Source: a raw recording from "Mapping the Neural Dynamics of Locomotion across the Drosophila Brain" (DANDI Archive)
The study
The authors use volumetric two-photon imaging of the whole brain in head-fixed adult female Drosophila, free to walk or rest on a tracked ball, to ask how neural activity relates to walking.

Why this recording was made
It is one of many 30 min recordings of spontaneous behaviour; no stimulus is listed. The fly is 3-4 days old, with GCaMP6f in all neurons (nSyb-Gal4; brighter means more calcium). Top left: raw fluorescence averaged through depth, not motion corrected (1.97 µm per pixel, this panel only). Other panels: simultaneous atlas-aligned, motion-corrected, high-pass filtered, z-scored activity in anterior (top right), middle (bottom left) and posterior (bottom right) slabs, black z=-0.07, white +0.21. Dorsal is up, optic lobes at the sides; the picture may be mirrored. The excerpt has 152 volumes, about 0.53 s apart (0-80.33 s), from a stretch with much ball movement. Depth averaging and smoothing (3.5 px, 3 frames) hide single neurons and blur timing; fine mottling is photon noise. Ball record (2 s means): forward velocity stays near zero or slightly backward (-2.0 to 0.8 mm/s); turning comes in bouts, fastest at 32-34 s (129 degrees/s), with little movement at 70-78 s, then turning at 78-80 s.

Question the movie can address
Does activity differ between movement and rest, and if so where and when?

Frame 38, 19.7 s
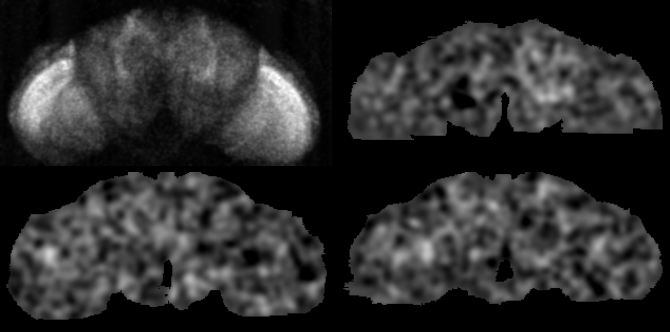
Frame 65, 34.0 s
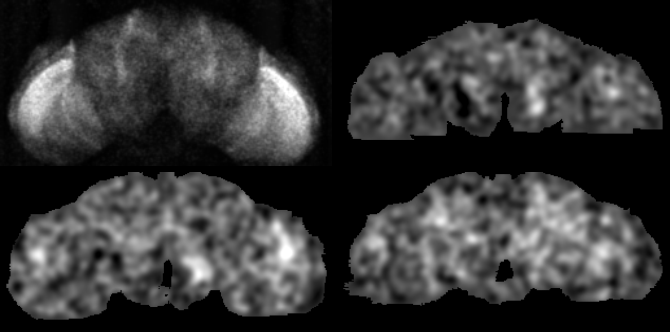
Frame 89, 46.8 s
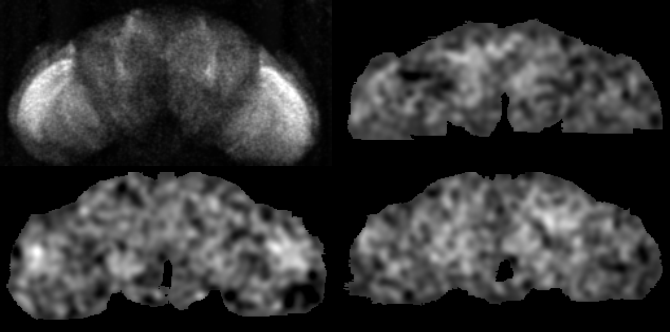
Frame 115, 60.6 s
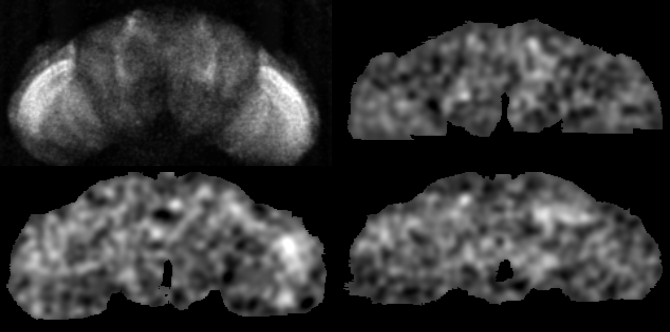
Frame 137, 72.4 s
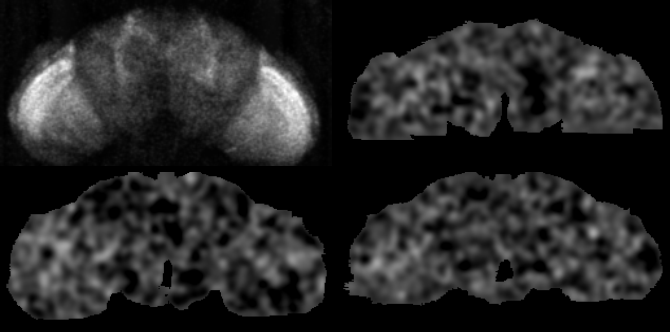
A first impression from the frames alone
The anterior premotor pair seems to sit in long left-right regimes of tens of seconds that span several turning bouts. Seen: the member on the image-left side is a trough at 16.0, 18.1, 19.7, 20.2, 22.9, 27.1, 29.8, 34.0 and 36.7 s, across several bouts and pauses. After the reversal near 39.4 s, the other member is the usual low one (43.1, 56.9, 59.6, 61.7, 72.4 s), with exceptions at 47.9 and 68.6 s and a double low at 29.8 s. The notes describe persistence through single pauses; the whole movie suggests a slower bistable-like bias beneath the bout-by-bout swings. Inference: a steering or handedness state with dwell times much longer than a turn. Silkmoth lateral accessory lobe neurons can hold one of two firing states [PMC4917559]. Only about two regimes fit in the excerpt, so chance is possible.

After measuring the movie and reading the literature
A fly steering area leans left, then right
In one of six flies, a mirror pair of spots near the brain's steering centres stayed tipped to one side for 26 seconds across several turning bouts and then mostly to the other for about 30, but random drift with a memory of a few seconds makes runs this long fairly often, so a separate slow left-right state is not shown.

The tests that would decide this could not be run: turn direction is not supplied, and 80 s holds only three periods. The one substitute test for persistence through pauses came out against a firm claim.

An insect's steering commands pass through the lateral accessory lobes, and in the silkmoth neurons there hold one of two firing states. The first reader saw a mirror pair in this region tipped to one side across several turning bouts and asked whether a slow left-right state lies beneath.

The tilt is real in this fly. The pair is the most left-right variable spot in the anterior slab, three times the typical level, and the same place is the peak in three of five other flies. The image-right member is higher in every frame from 13.5 to 39 s, the image-left member in 90% of frames to 70 s, however the region is drawn. The image-left member was also higher before 13 s. The anatomical name is inferred from position.

The slow state is not established. A run of 26 s occurs in one of six flies. Random drift with a 5.5 s memory produces one in 12% of simulations and looks two-peaked as often. Within the run the tilt nearly vanishes at 29.8 s before renewing at the next strong bout. Over all flies the sign survives 23 of 35 bouts, seven of ten in this fly.

What stands is a left-right memory of several seconds, longer than every control pair in three of six flies. I first read it as held through pauses and reset by bouts. Correlation over 4.3 s is indeed higher in rest than across bouts (0.37 against 0.15), but not significantly once the turning record is shifted in time (p=0.12), it rests largely on fly_094, and this fly shows the reverse. Reversals do not concentrate at bouts. A model in which each bout sets the tilt fits with or without decay. Cause and mechanism are untested. Fly_094 exceeds its random process in bimodality (p=0.01, one of six), so a two-state process remains possible.

Processing could shape this. Motion is unlikely, but clipping at black flattens troughs into plateaus, depth averaging mixes neuropils, and the authors' high-pass filter limits slow trends and could add a rebound of opposite sign after a long tilt. The excerpt was picked for variable movement.

The nearest phenomenon is the zebrafish turning region, with activity outlasting turns by 5-10 s; the nearest in flies is mirrored accessory-lobe activity during turning. Neither passage reports dwell times in flies, but the source paper could not be opened.

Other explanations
1. Slow two-state steering or handedness bias: for, 26 s run across bouts in 1 of 6 flies; in 097 D carries over 4.3 s spanning a bout with r=0.41 and keeps sign across 7 of 10 bouts; hold-like kernels fit well; 094 bimodality. Against, 097 run p=0.12, near-zero D at 29.8 s, sign kept across only 23 of 35 bouts in all flies (r=0.24). About 0.2. 2. D follows signed turning or leg effort, several same-direction turns in a row: for, not excludable without sign or leg record; no significant rest hold in the pooled test. Against, D stays -0.117 to -0.112 during 14-18 s with turning of 5 degrees/s or less (one episode). About 0.22. 3. Goal or compass steering drive through PFL3: no heading or goal record. About 0.05. 4. Motion, registration or display artefact: against, focal, same place in other flies, no link to raw centroid. About 0.03.

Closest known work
Nearest in phenomenon: PMC4841782 (passages opened), zebrafish turning region: chains of same-side turns, activity decaying over 5-10 s after a turn. Same: left-right pair, slow memory; differs: vertebrate hindbrain, signed turns, perturbation. Nearest in place: PMC10168698 (passages opened), whole-brain Drosophila: mirrored LAL-PS and PPM2 components follow turning; passages seen give no dwell times. Left as new: only a several-second memory of left-right difference in this pair in 3 of 6 flies. Others: PMC4917559 (passages), silkmoth LAL flip-flop neurons, pheromone-triggered. PMC10171858 (passages), flip rate 0.1-0.6 per s in zebrafish. PMC10881393 (passages), PFL3 LAL asymmetry precedes turns by about 100 ms. PMC12279373 (passages), DNa01 sustained and DNa02 transient steering. PMC12778575 (passages), steering descending neurons of different speeds. PMC13641763 (passages), ant model with reciprocal LAL oscillator.

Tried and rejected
My first reading, that pauses hold the asymmetry and bouts reset it, failed. Pooled rest-only r at 4.3 s is 0.37 against 0.15 across bouts (12 control pairs -0.10 to 0.19), but circularly shifting the turning record gives p=0.12 for both rest r and the difference; without 097 p=0.11 and 0.10, without 097 and 094 p=0.45. By fly, rest r is 094 0.62, 105 0.29, 089 -0.12, 097 -0.25 (7 overlapping pairs); 100 and 087 have no usable intervals. In 097 and 089 the bout-spanning r is higher than the rest r. Sign kept across 32 of 41 gaps (r=0.72) is inflated by short gaps; 18 of 25 for gaps of at least 4 s. L+R at rest has a similar or higher r than D (0.34-0.58), so no contrast. D has longer memory than L+R at 2.1 s in 097 and 089 clearly, not in 094 or 105. |D| against turning speed: r -0.24 to 0.09. The flip detector placed some crossings out of order. Middle-slab ventral (r=0.56) and optic-lobe (r=-0.42) pairs are not validated proxies for turn direction.

